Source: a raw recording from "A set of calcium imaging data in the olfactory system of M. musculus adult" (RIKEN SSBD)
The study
Two-photon GCaMP imaging at several levels of the living mouse olfactory system, comparing activity during nasal airflow and during odors at several dilutions.

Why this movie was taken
It is one trial of a concentration series that includes valeraldehyde and benzaldehyde mixtures and blank trials. A tracheotomized mouse expressing GCaMP3 (brighter when calcium rises) is imaged in the olfactory bulb; the signal is inferred to be mitral/tufted cell dendrites in glomeruli. Odor: mixture containing valeraldehyde, 1:900 (inferred from the file label; proportions unknown). Artificial sniffing, one cycle per 0.6 s (inferred). Stimulus times are not recorded; onset near 55 s is inferred from sampled trials of the series, and the offset is not given. Both panels show the same 509 x 24 µm strip, 0.66 µm per pixel. Top: gray fluorescence, fixed contrast. Bottom: dF/F against the 48-53 s mean: black no change, red +30%, yellow +80%, white +150% or more, blue -25%, cyan -50%. There are 207 frames, 0.106 s apart, each the mean of 3 scans, covering 48.0-69.8 s of a 73 s recording. Blurred; no motion or bleaching correction. The recording was not chosen for its content and may be uneventful.

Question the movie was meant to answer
Does fluorescence in this strip change around odor delivery, and if so where, when and in which direction?

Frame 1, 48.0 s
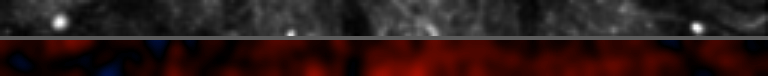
Mitral and tufted cells, the bulb's output neurons, extend apical dendrites into glomeruli, where axons of sensory neurons, typically sharing one odorant receptor, release glutamate onto them. Local interneurons inhibit both the axon terminals and the dendrites, so an odor can raise calcium in some glomeruli and lower it in others. In other work, airflow alone also drives this pathway: it excites sensory axons in about half of glomeruli and mitral dendrites in more of them (reviewed in PMC13116878). GCaMP3 reports the resulting calcium, and this trial asks how the aldehyde mixture alters activity already paced by artificial sniffs.

The dendrites are now in their pre-odor state, about 7 s before the inferred onset. Patches of textured neuropil separated by darker gaps, probably glomeruli and the tissue or vessels between them, cross the strip. A few compact bright spots about 6–7 µm across at half height are small for mitral or tufted somata, so they may be thick dendrites cut across or smaller cell bodies; their identity is uncertain. Calcium signal is modestly above the 48–53 s mean across much of the strip, most clearly in the central neuropil, and near or slightly below it in small areas toward one end. This broad, weak elevation could be one phase of sniff-driven activity, but spontaneous activity, slight tissue movement or a drifting baseline would look the same in one frame.

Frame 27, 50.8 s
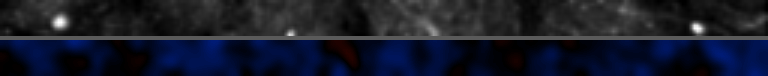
The dendrites are already cycling with the sniff in their pre-odor state. Calcium crests at about 48.1, 48.7, 49.3, 49.9 and 50.4 s and dips at about 48.4, 49.0, 49.6, 50.2 and 50.8 s, one rise and fall per inferred 0.6 s sniff. The swings are largest in the patches beyond the first dark gap, roughly 5–15% either side of the mean, and smaller in the neuropil before it. Most of the strip is slightly below its mean at 50.8 s, which is the trough of a cycle and need not mean inhibition.

Cycles differ between patches: near 49.3 s the process-containing patch beyond the first gap rises while the patch beyond the second gap stays low, and at 49.9 s both rise while the neuropil before the first gap does not. Neighboring glomeruli can therefore fluctuate partly separately, as expected if each tuft has its own sensory input and local inhibition. Airflow-driven input is the probable pacemaker, since sensory and output neurons lock to sniffing in other work (PMC7378796), though slight axial movement could share the rhythm. These swings are the background an odor response must exceed.

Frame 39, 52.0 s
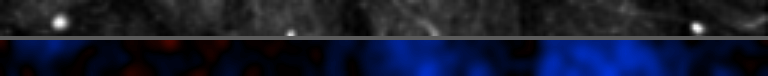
The mitral and tufted dendrites keep their pre-odor sniff rhythm, with unequal cycles. Signal crests at about 51.1 s in the process-containing patch and the patch beyond the second gap, falls across most of the strip by 51.4 s, recovers only weakly at 51.6–51.7 s, and by 52.0 s dips in these two patches to about 10–15% below the mean, the deepest so far. The neuropil before the first gap stays near baseline at that moment.

Airflow-evoked input probably rises and lapses each cycle, and the two patches beyond the first gap may share more of it. GCaMP3 usually decays over several hundred milliseconds, so a 0.6 s rhythm should appear as a shallow ripple on a tonic signal, as it does here. Sideways tissue motion at the sniff rate is under 0.1 µm, too small to produce it; axial movement is not excluded. The deeper dip precedes the inferred onset, so it should not be read as odor-evoked inhibition.

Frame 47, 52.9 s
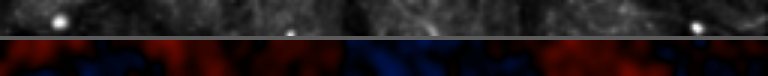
The mitral and tufted dendrites, still pre-odor, continue to cycle every 0.6 s, and the patches differ in timing. After the dip at 52.0 s signal is near baseline by 52.3 s, and a broader dip follows at 52.5–52.7 s. The neuropil before the first dark gap crests at 52.1 and 52.8–52.9 s, while the patch beyond the second gap crests only at 52.3 and 52.9 s. Averaged over the pre-odor cycles, the neuropil before the gap leads its neighbors by about 0.1 s. The process-containing patch stays mostly below its mean, a slow sag of up to about 13% with the rhythm on top.

Glomeruli probably receive airflow-driven input at different sniff phases, as other work has found, with local inhibition adding further delays. A consistent lead is harder to explain by the tissue moving as one body, although axial movement could still change different structures by different amounts.

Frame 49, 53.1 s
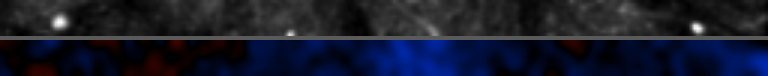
The mitral and tufted dendrites have entered another pre-odor dip, about 0.6 s after the last (52.6, now 53.1 s), so the sniff rhythm holds. The glomerular patches do not fall together. Signal in the process-containing patch, already slightly below its mean at 52.9 s, sinks to about 10% below it by 53.1 s. The patch beyond the second gap stays weakly raised at 53.0 s, then drops just below its mean by 53.1 s, while the neuropil before the first gap has already started down. Tissue at the near end remains mixed around baseline.

Airflow-driven input probably wanes at different times in different glomeruli, perhaps with local inhibition shaping the fall. The change is only several percent of the total signal within 0.1 s, so calcium on a tonic level need not clear fully to produce it, though frame noise or axial movement may add to it. The dip is no deeper than that at 52.0 s, and it also precedes the inferred odor.

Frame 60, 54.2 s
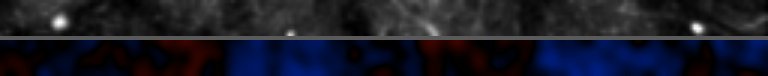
The mitral and tufted dendrites remain in their pre-odor state, and the rhythm brings another strip-wide upswing after several cycles in which the patches were less aligned. The neuropil before the first dark gap rises alone at 53.3 s, and by 53.5 s the process-containing patch and much of the strip have joined it. Nearly all of it is below the mean at 53.7–53.8 s, about 0.6 s after the last dip. The process patch and parts of both ends rebound at 54.0 s. By 54.2 s the neuropil before the first gap and the far patch have dipped again, while the process patch is near baseline.

The process patch therefore only sagged for about a second rather than losing its input. The earlier rise and fall before the first gap again fits airflow input reaching that glomerulus at an earlier sniff phase. Axial movement may contribute, since fine texture varies slightly with the rhythm. None of this exceeds the earlier baseline range or suggests an odor response.

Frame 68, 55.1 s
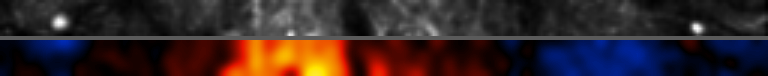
The mitral and tufted dendrites of one glomerulus have begun the first response to exceed the pre-odor range, at about the inferred odor onset. After a strip-wide dip at 54.3 s and a mixed, weak recovery, calcium in the neuropil before the first dark gap starts up at 55.0 s, then jumps to roughly 50–60% above baseline within about 0.1 s. The active territory is about 70 µm wide, a plausible glomerular size, and stops sharply at the gap. Its compact bright spot rises proportionally less. In the series' blank trial this tuft does not respond, so the odor is the probable cause.

Sensory axons sharing a receptor sensitive to the mixture probably release glutamate onto this tuft together, triggering burst firing and calcium entry. The process-containing patch rises only weakly, mainly beside the gap, from weaker input or scattered light. The patch beyond the second gap remains low, as in earlier dips, so this is not clear inhibition. Movement alone is unlikely to explain so large and confined a rise with the bright spots still in place. One frame cannot show whether it will last.

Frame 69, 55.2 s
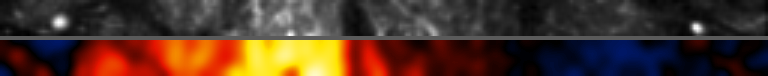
The odor response is now building in the first glomerulus and recruiting tissue beside it. In the neuropil before the first dark gap, calcium climbs from roughly 55% to about 95% above baseline, so the jump at 55.1 s was not a one-frame flicker. Over the same 0.1 s, about 95 µm of neuropil on its near-end side goes from almost no change to roughly 30–50%. Two stronger areas within it suggest one or two more glomeruli.

These dendrites probably receive odor drive about 0.1 s later in the same sniff; the first tuft also led its neighbors by about 0.1 s before odor, so its sensory axons may simply be active at an earlier phase. Slower or weaker odor drive is another possibility. Excitation spreading from the first tuft or scattered light is possible, but the separate peaks argue against scatter alone. Across the gap, the process-containing patch still rises only modestly, mostly at its edge. The patch beyond the second gap stays slightly low, within its pre-odor range, so inhibition remains unproven.

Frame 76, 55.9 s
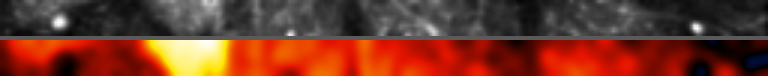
The odor response has shifted between glomeruli. The first tuft holds near 80–95% above baseline until 55.6 s, then falls to roughly 40% by 55.9 s. The sharply bounded second glomerulus on its near-end side, about 45 µm wide, keeps climbing and reaches about 135–150% by 55.7–55.8 s. A smaller patch beyond it peaks near 50% at 55.3–55.4 s and fades, and a separate patch at the near end only starts to rise at 55.8–55.9 s. These separate time courses argue against scattered light. The second glomerulus's drive is slower but at least as strong; its receptor probably has different kinetics or affinity for the mixture, while inhibition may help end the first burst.

Across the gap, dendrites in the far patch sink about 15% below baseline at 55.5–55.6 s, no deeper on average than before odor, so this is probably the usual sniff trough. By 55.9 s nearly the whole strip is raised, with 25–30% across the gap, beyond the pre-odor range and too much for movement alone: the next sniff is probably recruiting these glomeruli. In the blank trial both patches across the gap also rise around this time, so part of that recruitment may not be specific to the odor.

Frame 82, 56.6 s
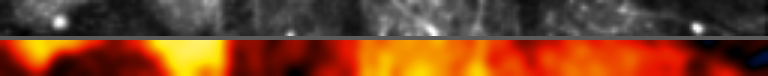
The odor response has spread across the first dark gap and is now paced by the sniff, with different glomeruli active at different phases. The process-containing patch and the far patch crest near 30–35% at 56.0 s, sag to roughly 15–20% by 56.3–56.4 s, then climb to about 60% and 40–45% by 56.6 s, one sniff cycle later. This exceeds the pre-odor range, so the far patch's dip was not the start of sustained inhibition. The blank trial shows a similar rise in the far patch and a brief one in the process patch, so only the excess, mainly the process patch's growing drive, can be credited to odor.

Meanwhile the first tuft falls from about 40% at 56.1–56.3 s to near 12%, probably as its sensory drive lapses or local inhibition outlasts it. The second glomerulus cycles between about 130% and 100%, its calcium probably summating across sniffs. At the near end another patch, distinct from the small one that flared at 55.3 s and is still fading, first peaks at 56.1–56.3 s near 60% and is rising again, so each sniff probably renews its input. Movement is unlikely to account for swings of this size.

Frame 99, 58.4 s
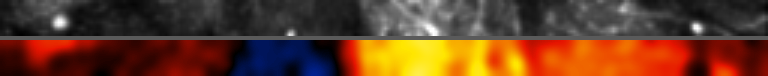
The odor response is redistributing: the glomeruli that responded first are shutting down while those across the first dark gap stay driven. The second glomerulus reaches about 105% at 56.9 s, then falls in sniff-spaced steps, rebounding to lower crests at 57.4 and 58.1 s, to roughly 13% by 58.4 s. The near-end patch fades with its own sniff ripple. Process-patch dendrites keep cycling, with crests near 75% at 57.2, 57.8 and 58.4 s, about 0.2–0.3 s out of step with the second glomerulus, so sensory drive probably reaches the two at different sniff phases. The far patch cycles in step with the process patch, peaking near 65% at 57.3 s, though the blank trial also reaches about 50% there.

The first tuft slips below baseline at about 57.3 s and is 7–8% down by 58.4 s. Pre-odor dips were as deep but lasted part of a sniff; here the sniff ripple itself is disappearing while neighbors keep cycling, so movement is a poor explanation. Interneuron inhibition could be suppressing it, but receptor adaptation, block of its sensory axons or loss of airflow-driven input would also silence it. Persistent activity across the gap argues against simple uniform recovery.

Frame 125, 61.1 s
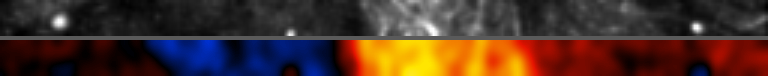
The glomeruli now split into driven and silenced groups. The second glomerulus, strongly excited until about 57 s, crosses baseline at about 59 s and sinks smoothly to about 15% below it, so its low at 58.4 s was part of a continuing decline rather than only a sniff trough. The first tuft stays a steady 8–9% down. Both have almost lost the sniff ripple: the first tuft's has shrunk from about 4% before odor to a fraction of a percent, while near-end and process patches keep theirs. Bleaching or tissue movement would not remove a rhythm selectively, so airflow-driven activity in these tufts has probably stopped. Lost or blocked sensory input fits well, since suppressed output-cell calcium usually comes with suppressed glutamate input (PMC8059884); strong lasting inhibition could do the same.

Process-patch dendrites cycle between about 40 and 75% above baseline, cresting every sniff, so their drive continues. The far patch fades from about 45% to 10% by 60.7 s, too slowly for GCaMP3 decay alone, so its input probably weakens over successive sniffs; a similar fade occurs in the blank trial.

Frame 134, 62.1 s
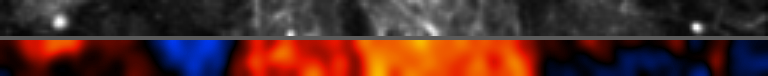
The first tuft abruptly escapes suppression, while the second glomerulus stays suppressed. Calcium in the first tuft is still about 8% down at 61.8 s, then climbs to about 20% above baseline by 62.0 s and 30% by 62.1 s. It again fills its roughly 70 µm territory and reveals fine dendrites, while the second glomerulus remains about 18% down. This sharp border argues against strip-wide movement and suggests synchronized bursting in one tuft. The offset is unrecorded, but in the blank trial and at 1:2700 raised signals also collapse at about 61.5–62 s, so odor delivery probably ends here. At 1:2700 this tuft instead bursts with every sniff until that time. A probable reading is that the stronger mixture blocked or adapted its sensory axons, or recruited more inhibition, and that falling concentration now frees it; single rebound firing is also possible.

The near-end patch peaks at about 61.4 and 62.0–62.1 s, one sniff cycle apart, so airflow pacing continues. Process-patch dendrites peak above 80% at 61.3–61.4 s and drop to just under 50% by 62.1 s, while the far patch slips to baseline, consistent with waning drive.

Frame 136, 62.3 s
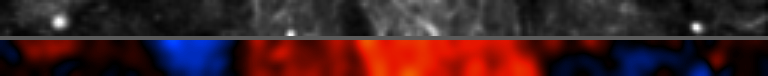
The first tuft's rise is already falling back, so calcium from its first burst is clearing before the next sniff. It drops smoothly from about 30% to 15% above baseline by 62.3 s, dimming across the whole territory and lasting longest in a small area near its compact bright spot. Process-patch dendrites decline with it, from just under 50% to about 30%, and the near-end patch fades too.

This shared fall probably marks the end of one sniff's input, with GCaMP3 calcium clearing as firing stops. Halving in about 0.2 s is fast for this indicator, but this tuft showed almost no sniff-locked change while suppressed, so movement can add little. The second glomerulus stays about 19% down and the far patch hovers at baseline, which also argues against a strip-wide shift. The second glomerulus missing this cycle suggests that its suppression or lost input persists independently of its neighbor's. Whether the escape is one brief burst or a return of drive is not yet decided; a renewed rise near 62.6 s would support sniff pacing.

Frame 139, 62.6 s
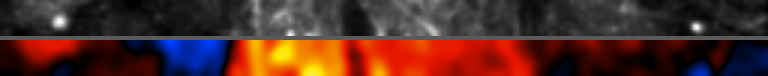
The first tuft fires again one sniff after its escape, and harder, so its drive is returning in sniff-paced bursts. Calcium bottoms near 12% above baseline at 62.4 s, reaches about 30% at 62.5 s and about 60% by 62.6 s, twice the previous peak of roughly 30%. This is the renewed rise that sniff pacing predicted. Because calcium had nearly cleared first, the larger peak probably reflects stronger bursting rather than summation, as sensory axons recover or inhibition recedes. Single rebound firing now fits less well.

Activity is strongest in small areas near the compact bright spot, perhaps dendrite branches with denser input. Process-patch dendrites hold near 25–35%, cresting slightly at 62.5 s but not sharing this upswing. The second glomerulus stays about 19% down beside the burst, arguing against strip-wide movement and consistent with its own lasting suppression, possibly reinforced by lateral inhibition. The far patch flickers around baseline, with its small sniff crest at 62.5 s.

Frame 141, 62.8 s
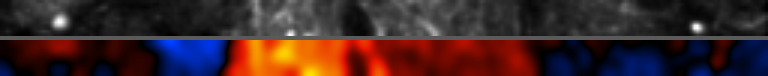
The two tufts flanking the first dark gap now move apart. The first tuft holds its second burst, near 65–70% above baseline at 62.7 s and easing to about 55% by 62.8 s, while process-patch dendrites fall from about 30% to 15%. The process patch's sniff peaks have shrunk from above 80% at 61.3–61.4 s, so its sensory drive is probably waning as the first tuft's returns. This fits a falling odor concentration, with offset probably near 62 s, though the movie does not record it.

A narrow band beside the gap stays higher than the rest of the process patch, perhaps from differently driven dendrites or light scattered from the first tuft. The far patch and near-end patch sag too, the far patch to just below baseline, as expected at their shared sniff trough, which deepens the process patch's fall. The second glomerulus remains about 19% down, missing this cycle as well.

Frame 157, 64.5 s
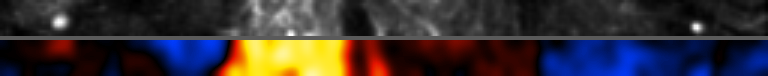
The first tuft's late excitation has grown into strong sniff-paced bursts that regain the strength of its first odor response. Its calcium peaks near 95–108% above baseline at 63.2, 63.9 and 64.5 s, about one sniff apart. The troughs between rise from about 12% at 62.4 s to 35% at 63.0 s and 50–55% at 63.6 and 64.2 s, so calcium now probably summates across bursts. Its baseline already includes airflow activity, so simple return of airflow drive is not enough. Sensory axons escaping block or adaptation as odor falls would fit, as would disinhibition.

Process-patch dendrites, waning overall, crest at about 63.0, 63.7 and 64.3 s with 20–30% and drop to 5–10% just as the first tuft peaks or just after. The tuft now peaks about 0.2 s after them, whereas before odor it led them by about 0.1 s, so its bursts have moved to a later sniff phase. The far patch keeps the process patch's timing while sliding to about 15% below baseline, so its dips at the tuft's peaks probably reflect sniff phase rather than lateral inhibition. The second glomerulus stays about 18% down throughout, missing every sniff.

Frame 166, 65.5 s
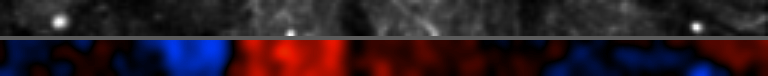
The first tuft's late excitation is running down, still paced by the sniff. Calcium falls from about 95% above baseline at 64.5 s to roughly 43% by 64.8 s and recovers only to about 65% at 65.0–65.1 s, one sniff later. It then drops to about 23% by 65.5 s, well below the 50–55% troughs of the preceding cycles. Each sniff probably triggers a weaker burst, and GCaMP3 calcium clears further between bursts. Falling odor drive or returning inhibition would both fit.

Process-patch dendrites rise only to about 15% at 64.8–64.9 s and are near baseline by 65.4–65.5 s, so their odor drive is probably almost spent. The far patch dips about 16% at 65.1 s and nearly recovers by 65.5 s, in its usual step with the process patch. Only the second glomerulus stays steadily about 19% down without a ripple, supporting lasting suppression or lost input there.

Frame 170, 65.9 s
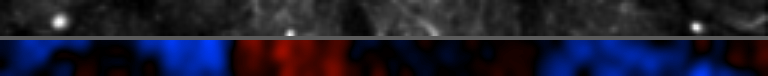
The first tuft's late excitation is close to spent, with the latest sniff evoking hardly any burst. Its calcium holds near 25% above baseline at 65.6–65.7 s, roughly one sniff after the 65.0–65.1 s peak, then slides to about 10% by 65.9 s. Successive peaks of about 95%, 65% and now 25% trace a waning wave. Each sniff probably delivers less sensory drive, or returning inhibition meets it, and residual calcium clears between bursts.

Beyond the first dark gap, process-patch dendrites slip slightly below baseline at 65.8 s and recover by 65.9 s. The far patch sinks to about 16% below baseline, easing at 65.9 s. Both are back near their pre-odor range, so they probably show little but the sniff rhythm now. The second glomerulus stays about 20% down throughout, so its suppression or lost input is outlasting its neighbor's excitation.

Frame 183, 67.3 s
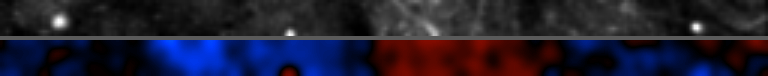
The first tuft's late excitation has ended, and its dendrites have slipped back below baseline. Its calcium drops from about 10% above baseline at 65.9 s to baseline by 66.1 s, then to about 8% below at 66.6 s and 12% below by 67.3 s. It has lost not only the odor bursts but also the sniff ripple it had before odor, so airflow-driven activity has probably been silenced, by lost sensory input or strong inhibition. The second glomerulus, about 20% down and also without a ripple, is in the same state. The first tuft's compact bright spot remains slightly above baseline; the tissue has drifted by roughly half a micrometer in places since the start, bringing more of this edge-cut spot into the strip, so drift is the likely cause.

Process-patch dendrites still cycle, reaching about 5–10% at 66.1, 66.6 and 67.3 s and dipping slightly below baseline between. This resembles pre-odor sniff-paced activity. The far patch falls and recovers in step with them, around a mean about 10% below baseline.

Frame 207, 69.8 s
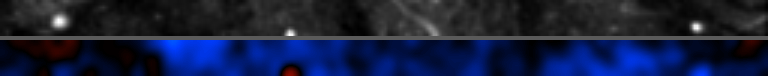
The glomeruli have settled into a low post-response state, with no new burst before the movie ends. The second glomerulus stays about 20–22% below baseline and the first tuft about 13%, and neither shows the sniff ripple it had before odor. Suppression of the second has now lasted over 10 s, roughly 18 sniffs. Other patches keep cycling and the blank trial shows no such lows, so bleaching and movement are poor explanations. These tufts have probably lost their airflow-driven activity, through adapted or silenced sensory axons or through lasting inhibition.

Process-patch dendrites keep the airflow rhythm to the end, cresting every 0.6 s at about 4–11% and dipping to about 5–9% below baseline, with the last frame in a trough. Their odor drive is therefore spent, but their sniff-paced drive is not. The far patch cycles between roughly 5 and 18% below baseline, and the near-end patch ripples just below baseline.

The first tuft's bright spot flickers between baseline and about 15% above it while its tuft stays low, so slow tissue drift and small shifts across the strip's edge explain it better than slow calcium clearance.

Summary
Mitral and tufted cell dendrites receive glutamate from sensory axons in glomeruli, while interneurons inhibit both partners. GCaMP3 reports the resulting calcium on top of activity driven by airflow. Before odor (48.0–54.9 s), every patch rippled at 0.6 s, the inferred sniff cycle, with the first tuft leading its neighbors by about 0.1 s.

At 55.0–55.1 s the first tuft jumped about 55%, reaching 95% before fading. The second glomerulus followed within about 0.1 s, reached about 135–150% at 55.7–55.8 s and was still near 105% at 56.9 s. Process-patch dendrites were recruited by about 56 s and cycled at 40–80% until about 62 s, while the far patch faded sooner.

The first tuft lay 7–9% below baseline from about 58 to 61.8 s, having lost its sniff ripple, then fired a second wave of sniff-paced bursts, peaking at 95–108% at 63.2–64.5 s and ending by 66.1 s. The second glomerulus crossed baseline near 59 s and ended about 20% down, also without a ripple. The process patch kept its rhythm to the end. Adaptation or block of sensory axons and local inhibition could together produce these sequences.

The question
Yes: fluorescence changes around odor delivery, in both directions and differently in each glomerulus. Increases clearly exceed the pre-odor range from 55.1 s in the first tuft and 55.2 s in the second glomerulus, and neither responds in the series' blank trial. Across the first dark gap the answer is partial: the blank trial also rises there from about 55.6 to 62 s, by up to 50% briefly in the process patch and as much in the far patch. The process patch's sustained 40–80% is well above its blank, but most of the far patch's rise is not clearly odor-specific. Leftover odor or valve switching could cause the blank signal.

Decreases are also answered: the lows in the first tuft (57.3–61.8 s and after 66.4 s) and the second glomerulus (59–69.8 s) come with loss of the sniff ripple and are absent from the blank, so activity there probably fell; the cause is unknown. Offset is unrecorded, but the blank and the 1:2700 trial both lose their raised signals at about 61.5–62 s, so the late wave probably starts at offset. One trial per condition and uncorrected movement remain limits.

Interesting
1. The first tuft responds twice, with silence between. At 1:2700 it instead bursts with every sniff until about 61.5 s, with no silence and no second wave. The silence therefore probably depends on concentration, and the second wave may be the tuft passing back through an effective concentration as odor clears. Block or adaptation of sensory axons is one guess; inhibition that grows with concentration, proposed for other mouse glomeruli (PMC11908152), is the alternative. Record odor concentration with a photoionization detector, vary dilution and pulse length, and image calcium in the axons.

2. The second glomerulus, and at times the first tuft, falls below a baseline that includes airflow activity and loses its sniff ripple (about 4% before, under 0.5% after), while neighbors keep theirs. Movement or bleaching cannot do this. Lost sensory input is favored by work in which suppressed output-cell calcium nearly always came with suppressed glutamate (PMC8059884), but inhibition is not excluded. Stop airflow to see whether fluorescence falls to the same level, image glutamate, and block GABA receptors locally.

3. Glomeruli fire at different sniff phases, and odor shifts them. The first tuft led the process patch by about 0.1 s before odor but followed it by about 0.2 s in the late wave, while the far patch stayed in step with the process patch. This could encode odor identity or strength in timing. Confidence is moderate: summating calcium delays peaks, and it is one trial. Record the sniff signal, add a calcium-insensitive red marker, and average over many sniffs.

